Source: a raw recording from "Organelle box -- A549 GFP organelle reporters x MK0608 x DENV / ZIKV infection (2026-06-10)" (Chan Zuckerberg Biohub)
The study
Live A549 human lung adenocarcinoma cells, each well carrying one GFP organelle marker and one mCherry virus reporter, are imaged in 3D every 6 h with or without dengue or Zika virus, in the antiviral MK-0608 (a chemical inhibitor of viral genome replication) or its solvent DMSO.

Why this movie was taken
It is one of 16 fields of the Zika plus MK-0608 (30 µM) condition, well D4, collected for comparison with Zika plus DMSO and with uninfected cells in either MK-0608 or DMSO. Nobody chose it for what it shows. Top left: GFP-SEC61B (endoplasmic reticulum), maximum projection, perhaps not the cells' whole depth. Top right: label-free phase, one plane. Bottom left: mCherry pAL17, a Zika translocation sensor; from general knowledge, such sensors are anchored in the endoplasmic reticulum and enter the nucleus once cut by the viral protease. Bottom right: merge, GFP green, mCherry magenta. Four frames, at 0, 6, 12 and 18 h after the first; filming began a few hours after virus addition, exact delay and dose not given. 0.352 µm per pixel; fixed contrast, gamma 0.7, bright parts can saturate; no bleaching, drift or focus correction. Cells can move, divide or detach unseen between frames.

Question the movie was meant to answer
Do the sensor's location, the ER marker or the cells change over 18 h in virus-exposed, MK-0608-treated cells, and if so in which cells and when?

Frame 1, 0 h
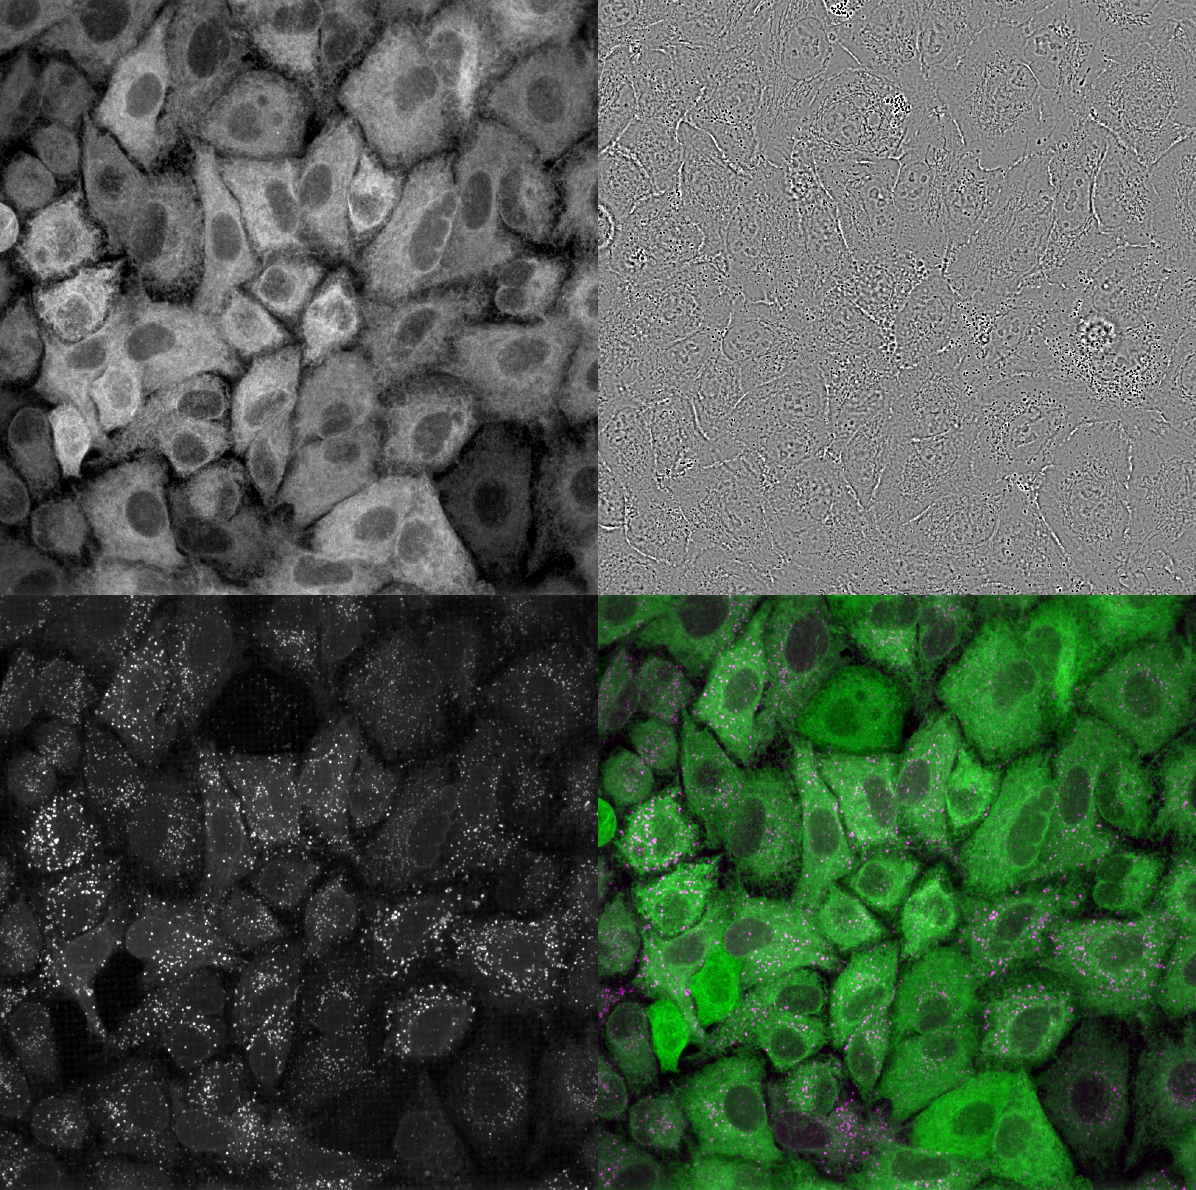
These A549 cells form a nearly confluent epithelial sheet, and their endoplasmic reticulum (ER) is both the site Zika would use and the anchor for its reporter. SEC61B, a translocon subunit, marks the ER. In other work, Zika's genome is translated at this membrane, the viral NS2B-NS3 protease cuts the polyprotein, and replication remodels the ER, often into a dense perinuclear mass. MK-0608, a nucleoside analog, should block genome copying. Incoming RNA could still be translated, but probably yields too little protease to cut much sensor, so the test is whether mCherry stays out of nuclei.

At this point the ER looks intact: SEC61B fills the cytoplasm as a fine network, thins toward cell edges and outlines the nuclear envelope, leaving nuclei dark. Several small, compact cells are brighter, probably because they are thicker or express more marker. No cell shows a convincing collapsed perinuclear mass.

The sensor forms cytoplasmic puncta over a dim haze, not a clean ER network; the puncta are probably aggregates or mCherry persisting in lysosomes. Faint haze overlaps some nuclei, but none stands out strongly, so there is no clear sign of cleavage. Expression varies, and a few SEC61B-positive cells almost lack sensor and cannot report infection.

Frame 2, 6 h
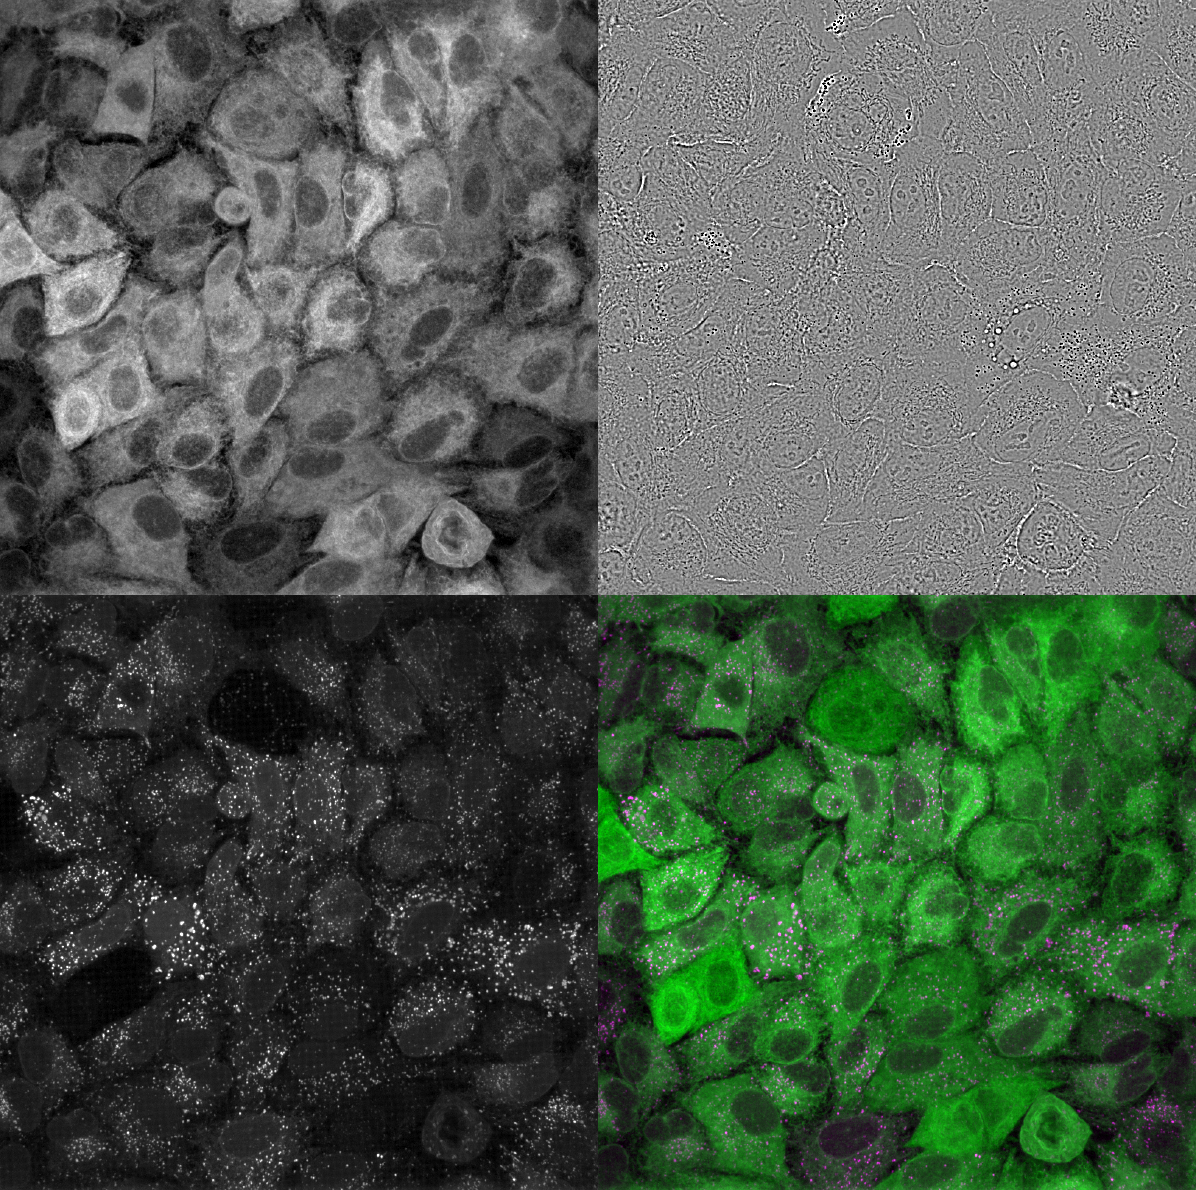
The sheet keeps rearranging, but it gives no clear sign of viral protease activity or ER takeover. Sensor still sits in cytoplasmic puncta, coarser in a few cells, and no nucleus stands out above its own cytoplasm. That fits blocked replication, but also uninfected cells or too little time. The virus itself can act this early: infected vehicle-treated cells already show about five sensor-filled nuclei per field at 6 h, so absence here suggests the drug is holding protease back.

Of two neighbouring, SEC61B-bright cells that almost lack sensor, one has spread while the other stays compact. Both keep nearly the same SEC61B brightness, so strong marker expression explains it at least as well as thickness. Near the lower edge, one cell has rounded up, with SEC61B in curved layers around an irregular dark centre that also excludes sensor. It is probably entering or in mitosis, when ER is cleared from chromosomes, though stress-related rounding is possible without a DNA marker. A small round SEC61B- and sensor-positive body now sits among spread cells, perhaps a detaching cell or fragment. In one cell large refractile vesicles, almost absent at 0 h, now ring the nucleus; its nucleus has gained no sensor. Elsewhere, the ER network and nuclear envelopes remain intact.

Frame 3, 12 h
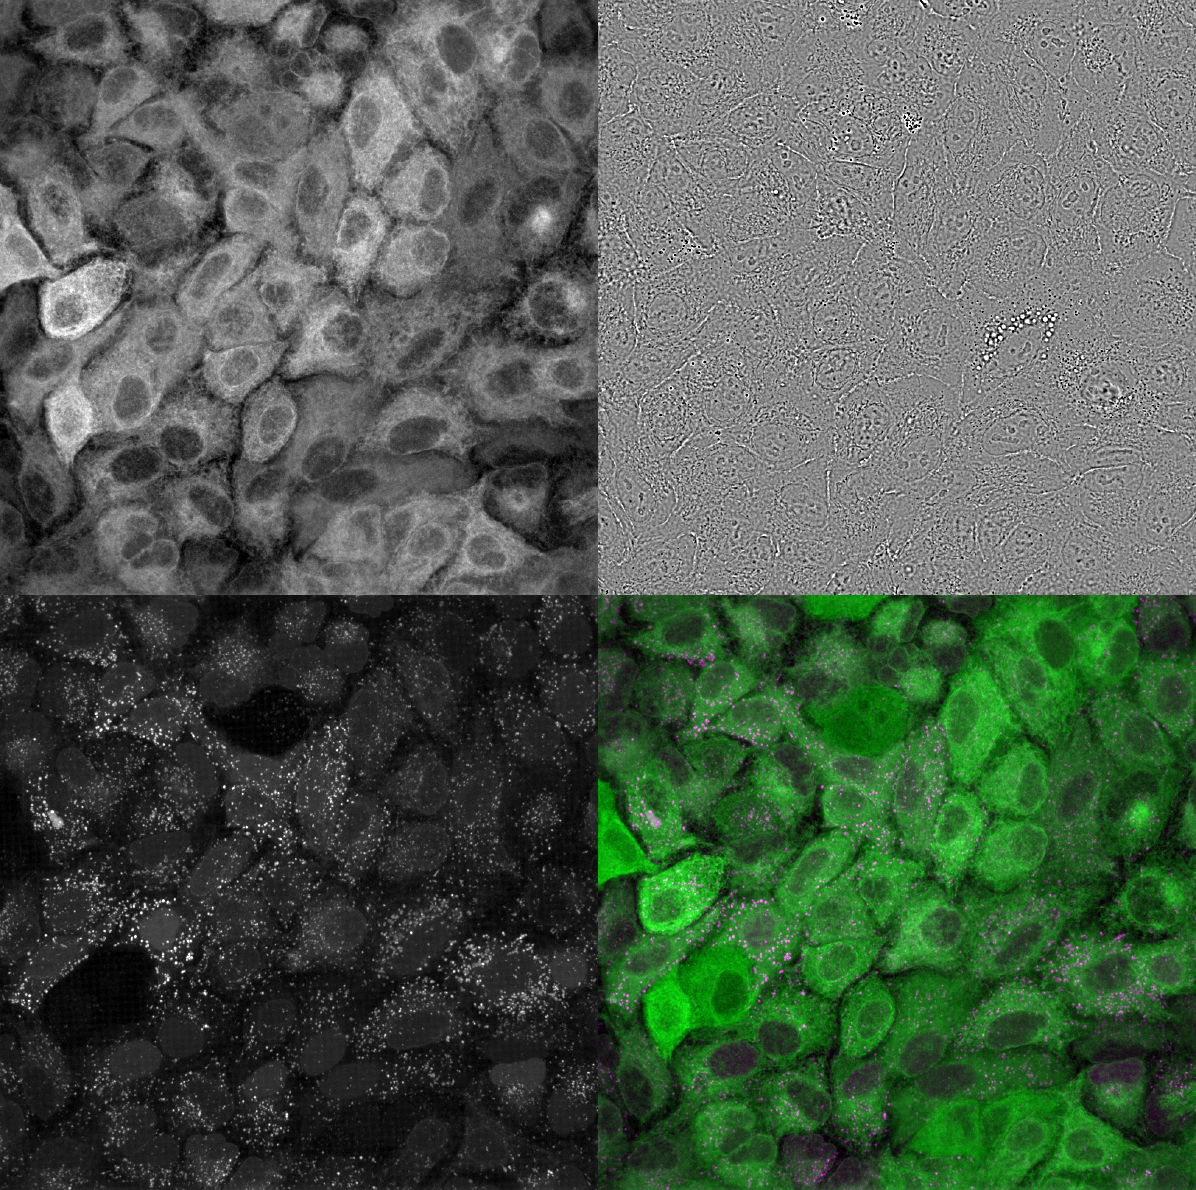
Viral protease activity now becomes detectable in a minority of these cells. Most mCherry remains in cytoplasmic puncta, but about nine nuclei carry smooth sensor at 1.6 to 2.7 times the level just outside them, where none stood out at 6 h. Most lie in the lower half of the field; the brightest is surrounded by coarse puncta beside the sensor-poor pair. High expression alone would brighten the cytoplasm too, and uninfected cells at 12 h show at most one weak case, so cleavage of released sensor is the likely cause. Infected vehicle-treated cells have about 25 such nuclei per field by now, so MK-0608 appears to be delaying the virus rather than blocking it.

The SEC61B network stays open in most cells, but several now hold a dense spot or ring of ER beside the nucleus. One toward the right edge has roughly doubled its contrast since 6 h without nuclear sensor, while one near the lower edge has clear nuclear sensor. This pairing fits early viral remodelling, although local thickening could contribute.

The rounded cell is gone, and adjoining flat cells with intact nuclear envelopes occupy its area. That favours completed mitosis, though the division went unseen. In phase, one cell's perinuclear vesicles have multiplied into a crescent, probably lipid droplets or vacuoles; its nucleus shows no clear sensor gain, so this need not be viral.

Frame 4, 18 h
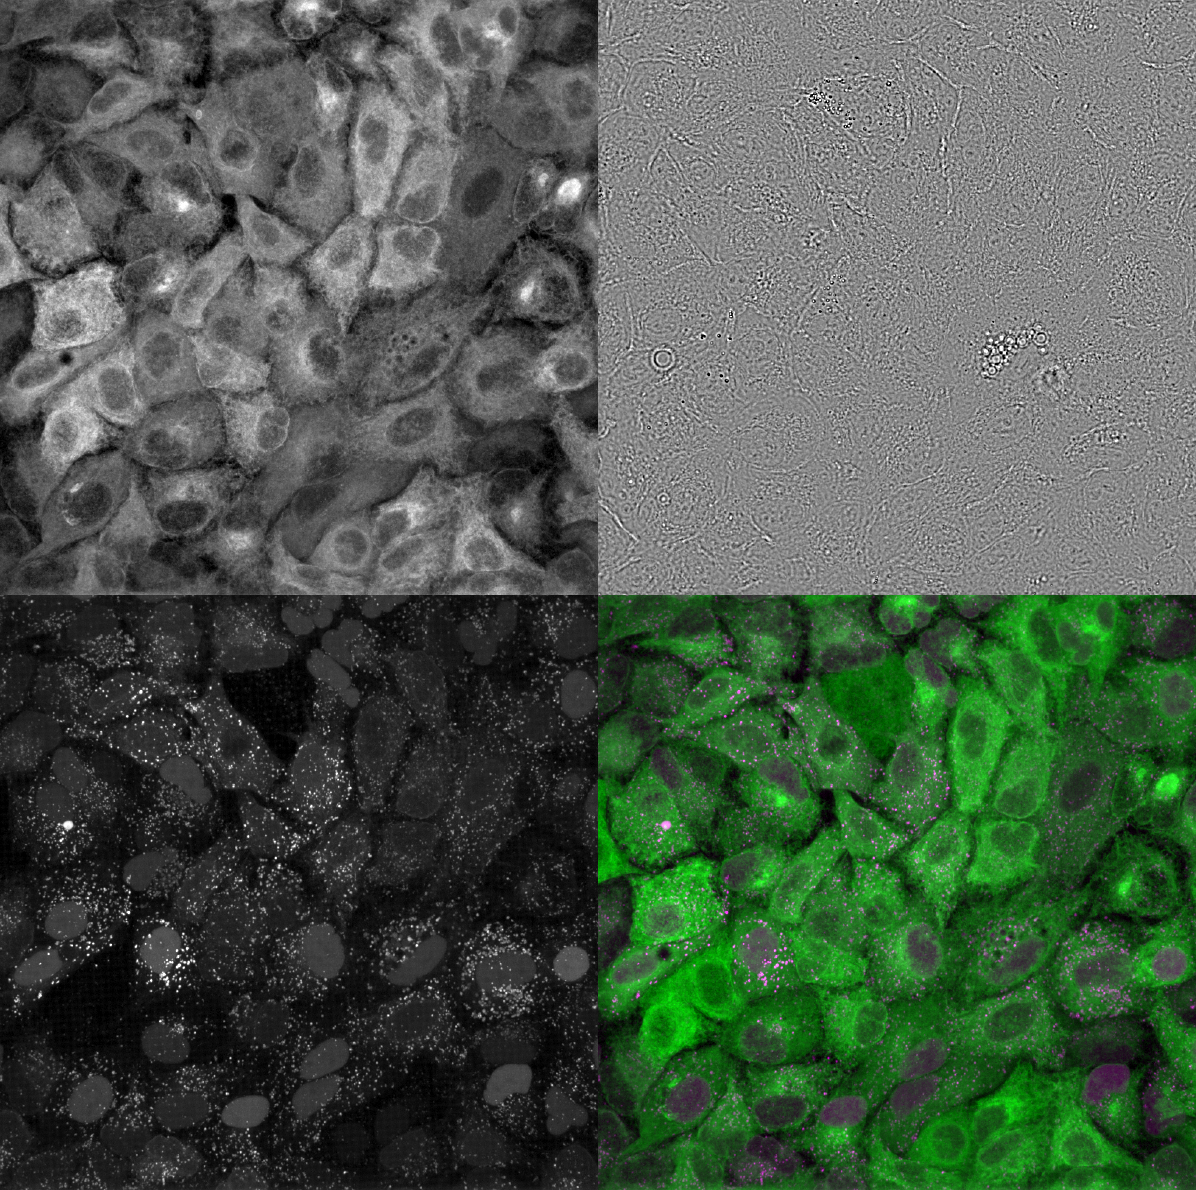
Viral protease is now active in many of these cells despite MK-0608. About 25 nuclei carry smooth mCherry at least 1.4 times their surroundings, many more than doubled, while others in the same field stay dim. Uninfected cells, with or without the drug, show no such filling at 18 h, so neither background nor MK-0608 itself explains it. Nuclei already raised at 12 h, including the one beside the sensor-poor pair, are among the brightest, as expected if released mCherry keeps accumulating there.

The ER is being reorganised too. SEC61B has condensed into dense patches or crescents beside the nucleus: strong patches rise from a few to about 13, against about one in uninfected fields. Many of these cells have sensor-filled nuclei, and perinuclear ER clusters hold replication proteins in Zika-infected HeLa cells [PMC10754076]. Some cells with dense ER show little nuclear sensor, probably because they express little of it, while some sensor-positive nuclei sit in open ER.

The vesicle-rich cell has doubled its nuclear sensor, and its vesicles exclude ER as round holes, so a viral link is possible. The sheet remains largely intact. Infected vehicle-treated cells reached this extent of nuclear filling by 12 h and now have several times more dense ER, so the drug probably slows infection by about six hours, with partial escape.

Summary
Zika is translated at the ER, where its protease should also cut the ER-anchored sensor and release mCherry into the nucleus. MK-0608 should prevent genome copying and so keep protease scarce. At 0 and 6 h, the A549 sheet showed open SEC61B networks, mostly punctate cytoplasmic sensor and only faint nuclear haze. Cells kept moving and spreading; one rounded at 6 h and was replaced by flat cells at 12 h, probably after an unseen division. At 12 h, about nine nuclei carried sensor 1.6 to 2.7 times above their surroundings, and several cells had a dense ER spot beside the nucleus. By 18 h, about 25 nuclei had filled with mCherry, and strong ER patches had risen to about 13. Uninfected fields showed neither change, and vehicle-treated infected fields showed both about six hours sooner. Viral protease activity and ER remodelling therefore proceed despite the drug, but later. Partial escape of replication is probable, because reported half-inhibitory doses for this compound against flaviviruses, 5 to 15 µM in other cells, are not far below 30 µM [PMC4862633]; viral RNA was not measured. The sheet stayed largely intact.

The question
Largely answered. The sensor changes location in a subset of cells: no clear nuclei at 6 h, about nine at 12 h and about 25 at 18 h, with a second field of the same well giving none, six and 24. SEC61B condenses in several cells at 12 h and more at 18 h, not always those with sensor-filled nuclei. The cells mostly remain attached and flat, although one accumulates large vesicles. The changes depend on virus: one uninfected field each in drug and in vehicle lacked them, and their few dense ER patches declined. Two infected vehicle fields had about five filled nuclei at 6 h and about 25 at 12 h, so MK-0608 delays the response. Each condition is a single well, so the size of the delay is provisional; six-hour gaps blur onset, and sensor-poor cells cannot report cleavage.

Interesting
First, puncta persist around nuclei that fill with mCherry, notably beside the sensor-poor pair at 18 h. They may be a pool the protease cannot reach, such as lysosomal mCherry or aggregates; uninfected cells carry similar puncta. The persistence is clear, the explanation is a guess; lysosome staining and blots for cut and uncut sensor would test it.

Second, ER condensation and nuclear sensor are often uncoupled: cells near the right edge have dense ER with dim nuclei, while other filled nuclei sit in open ER. One right-edge cell condensed its ER by 12 h without nuclear sensor. Low sensor expression or differing infection stages could explain this; non-viral ER stress is less likely, since uninfected drug-treated cells did not condense their ER. I am moderately sure of the mismatch; staining for NS3 and double-stranded RNA in the same cells would test it.

Third, one cell's vesicles appear in phase between 0 and 6 h, multiply by 12 h and exclude SEC61B clearly at 18 h, when its nucleus has doubled its sensor. They preceded clear cleavage, so they may be lipid droplets or vacuoles unrelated to infection. The sequence is fairly clear, but it is one cell; lipid and endosome dyes, with counts across control wells, would test it.

